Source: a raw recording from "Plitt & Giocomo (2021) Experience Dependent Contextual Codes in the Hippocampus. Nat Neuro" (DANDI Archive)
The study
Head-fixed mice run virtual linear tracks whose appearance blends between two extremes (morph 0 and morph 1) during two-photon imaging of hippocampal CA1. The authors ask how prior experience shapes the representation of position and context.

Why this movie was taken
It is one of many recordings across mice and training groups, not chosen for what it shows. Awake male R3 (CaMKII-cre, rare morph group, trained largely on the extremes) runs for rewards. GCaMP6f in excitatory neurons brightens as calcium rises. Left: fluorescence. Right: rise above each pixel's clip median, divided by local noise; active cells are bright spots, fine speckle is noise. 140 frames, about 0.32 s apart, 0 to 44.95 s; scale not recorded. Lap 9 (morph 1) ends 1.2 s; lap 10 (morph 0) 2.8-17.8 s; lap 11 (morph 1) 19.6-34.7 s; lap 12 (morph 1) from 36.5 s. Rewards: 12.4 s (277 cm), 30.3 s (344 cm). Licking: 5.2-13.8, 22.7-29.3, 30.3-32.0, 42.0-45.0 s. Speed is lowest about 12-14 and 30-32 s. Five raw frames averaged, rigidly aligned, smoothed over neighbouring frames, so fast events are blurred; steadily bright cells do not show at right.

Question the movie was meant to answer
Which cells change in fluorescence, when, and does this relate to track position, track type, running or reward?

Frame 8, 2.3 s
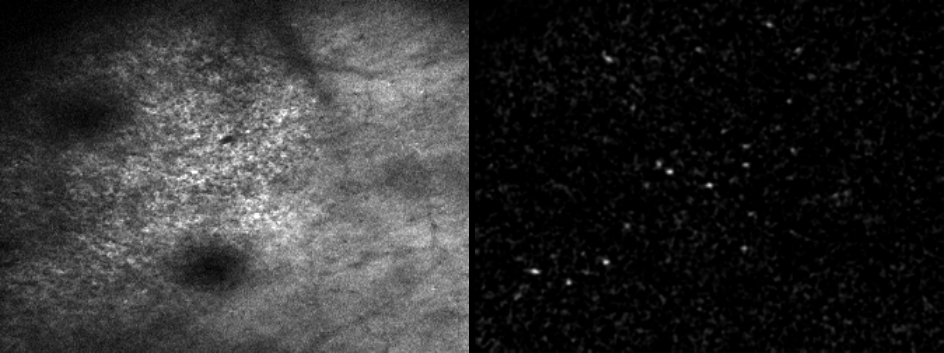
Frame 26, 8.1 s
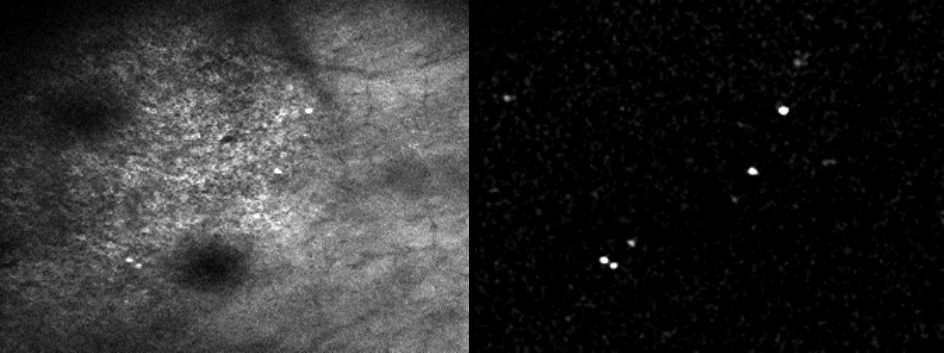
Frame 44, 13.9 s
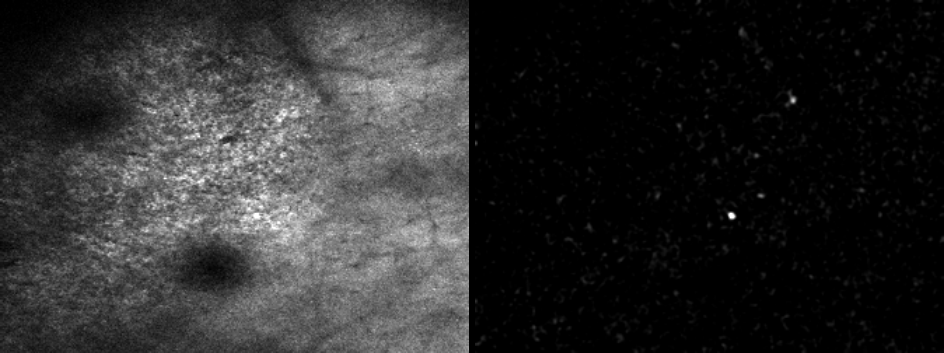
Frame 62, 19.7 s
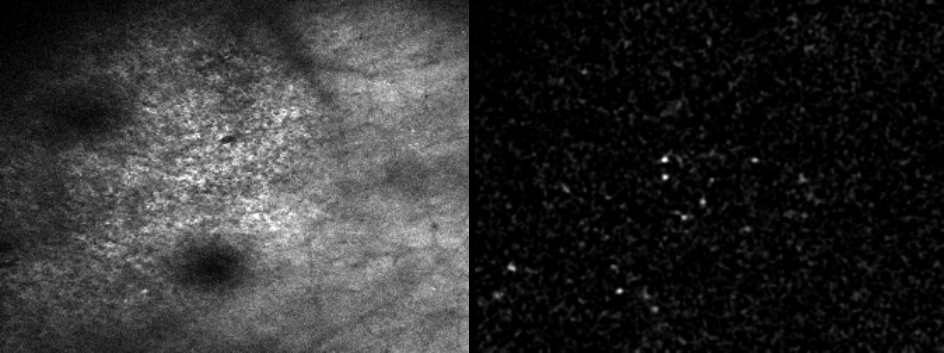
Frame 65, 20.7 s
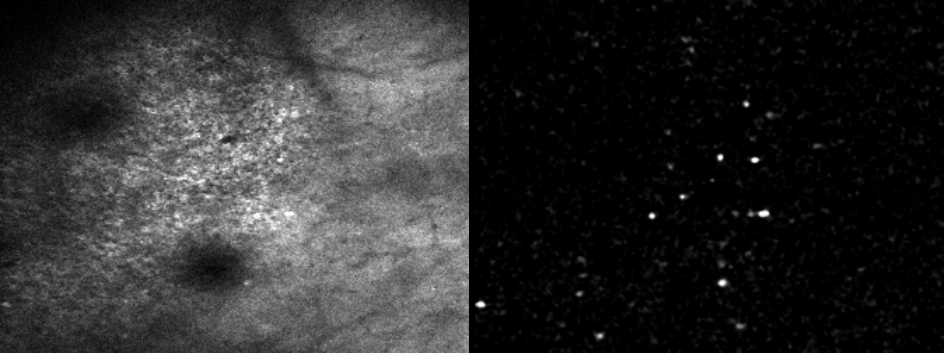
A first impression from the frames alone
A gap-specific ensemble, wider than the notes record, recurs between laps. Seen: at 2.3 s and 35.6 s, each about 1 s after a morph 1 lap ended, the same sites are lit. They are two adjacent central cells, one to their lower right, an elongated upper-left spot and two lower-left spots. The central lower-right cell and one small lower-left spot are also lit at 19.1 s, after the morph 0 lap. The lower-left members were not in the notes. Inference: CA1 may treat the gap as its own stretch of the task, with part tied to the lap just run and part common to all gaps. Matched cells spread across the field argue against chance or local tissue movement. Several of these spots are weak, and elapsed time, distance run and transition visuals stay confounded because speed was about 60 cm/s each time.

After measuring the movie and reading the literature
The same brain cells fire between laps
In a mouse running virtual tracks, each of the three pauses between laps in this clip lit up many of the same hippocampal cells in a similar order; whether the cells also remember which track was just run is not settled.

The test this claim most needs, sorting every gap of the session by previous and next track, cannot be run on 45 s clips. The small version that can be run is mixed, so I keep the recurrence and not the memory claim.

When this mouse leaves one virtual track and has not yet entered the next, a scattered set of CA1 cells becomes active in similar order. All six named sites exceed z 4 in gaps 1 and 3 and never pass 2.7 outside gaps. Without choosing sites by eye, 23 of 31 gap 1 cells return in gap 3 and 11 of 31 in gap 2; control windows give at most 1. Peak order is preserved in all three pairs, rank correlation 0.81-0.87. Pairs with gap 2 weaken at a strict threshold, to 1-3 cells.

The processing is unlikely to have made this. Five-frame averaging and 1-2-1 smoothing blur timing but cannot make cells recur 17 s apart; the display median and gamma were bypassed by using the left panel. The excerpt does limit us to three gaps. Motion is unlikely: spots lack dark partners beyond noise, background recurs at only 0.03-0.12, and the cells are quiet at similar speed on track. Slight axial motion in one plane remains possible.

The activity is a stretch of a continuing sequence: bands begin near a lap's end, cross the gap and enter the next lap. Most gap cells are nevertheless silent just before and after. Laps of different type differ over most of mid-track yet share the gap and first 60 cm. Timing follows lap end rather than reward in all three clips that distinguish them.

Does the gap remember the last track? In this clip, gaps after the same track start more alike and gaps before the same track end more alike. Among cells silent before the gap and peaking early, 82 of 210 recur after the same track and 36 of 156 after a different one. But only three of six same-track pairs are high. R3's later session shows no advantage, and R2, always on one track, ranges from 2/44 to 22/28. Reward place, running or drift are equally good accounts.

Recurrence appears in three of five other movies, R3 later, R1 and R2, the last mainly in one gap pair. R5 and F2 do not show it, with limited power. Time, distance and the visual transition stay confounded.

The source paper could not be opened. The nearest paper opened, PMC12229899, already describes CA1 activity through a comparable gray teleport. What may be left is dependence on previous and next track, which is untested here beyond three gaps per clip. The finding is real and mostly ordinary.

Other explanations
1. Chance or speckle: below 1%.
2. Tissue or focus motion: about 3%. Against: no lobes beyond noise, near-zero background recurrence except 0.12 for gaps 1-3, silence at similar speed, order. One imaging plane cannot exclude slight axial motion.
3. Speed or acceleration cells: about 5%; same speed on track does not activate them. Acceleration was not measured.
4. Response to the visual change at lap end: about 20% for part of the sequence; not testable separately.
5. Time or distance since reward: about 5% as main driver; lap-end alignment wins in 3 of 3 informative clips.
6. Slow calcium decay: can lift early-gap similarity, but pre-silent cells still recur, 16/24 and 18/25 for gaps 1-3.
7. For the history effect: ordinary lap-to-lap variability, reward position or running. About as likely as track history or more, since R2, all one track, gives gap pairs from 2/44 to 22/28.

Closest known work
PMC12229899 (Sosa, Plitt & Giocomo 2025; opened; text passages, no figures). Nearest. Same: same laboratory, two-photon CA1, virtual track, gray 'teleport' of about 50 cm plus jitter; activity examined throughout the teleport; track-relative fields densest at track start and end; reward-relative sequences extend sparsely into the teleport; some track-relative cells kept across environments (8.4% v 21.4% within). Differs: other task and focus; the passages I read do not sort the gap by previous and next track. Left as possibly new: only that sorting, which is unproven here.
PMC7544510 (opened): CA1 tiles a continuous virtual corridor and depends on distance run. Differs: no gap.
PMC9065029 (opened only at its citation of the source paper): context across drift; not about gaps in what I read.
PMC12712063 (not opened): time or distance ramping in CA1.
PMC10712950 (not opened): mixed time and distance cells.

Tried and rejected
Named-site traces in checks: wrong coordinates, discarded; a check corrects them. A check: memory failure after ROI detection. History effect as a general rule: weakened by a check and lowered. Order is not significant in 4 of 12 gap pairs across four clips (R3 later 1-2 p=0.13 and 1-3 p=0.10; R1 1-2 p=0.09 and 1-3 p=0.07; n=7-10). Reward alignment: rejected in 3 informative clips. R5 and F2: at or below control at both thresholds in the comparisons with usable controls (R5 18/83 v mean 15.1, maximum 21); strict threshold did not rescue them, and for F2 two a check comparisons lacked controls. Only weak on-track recurrence is seen in R5 (0.28), so these negatives are limited. R3 field of view across sessions: template r 0.48; cells not matched. Ten title-and-abstract searches found no paper on previous-track coding in a between-lap gap.

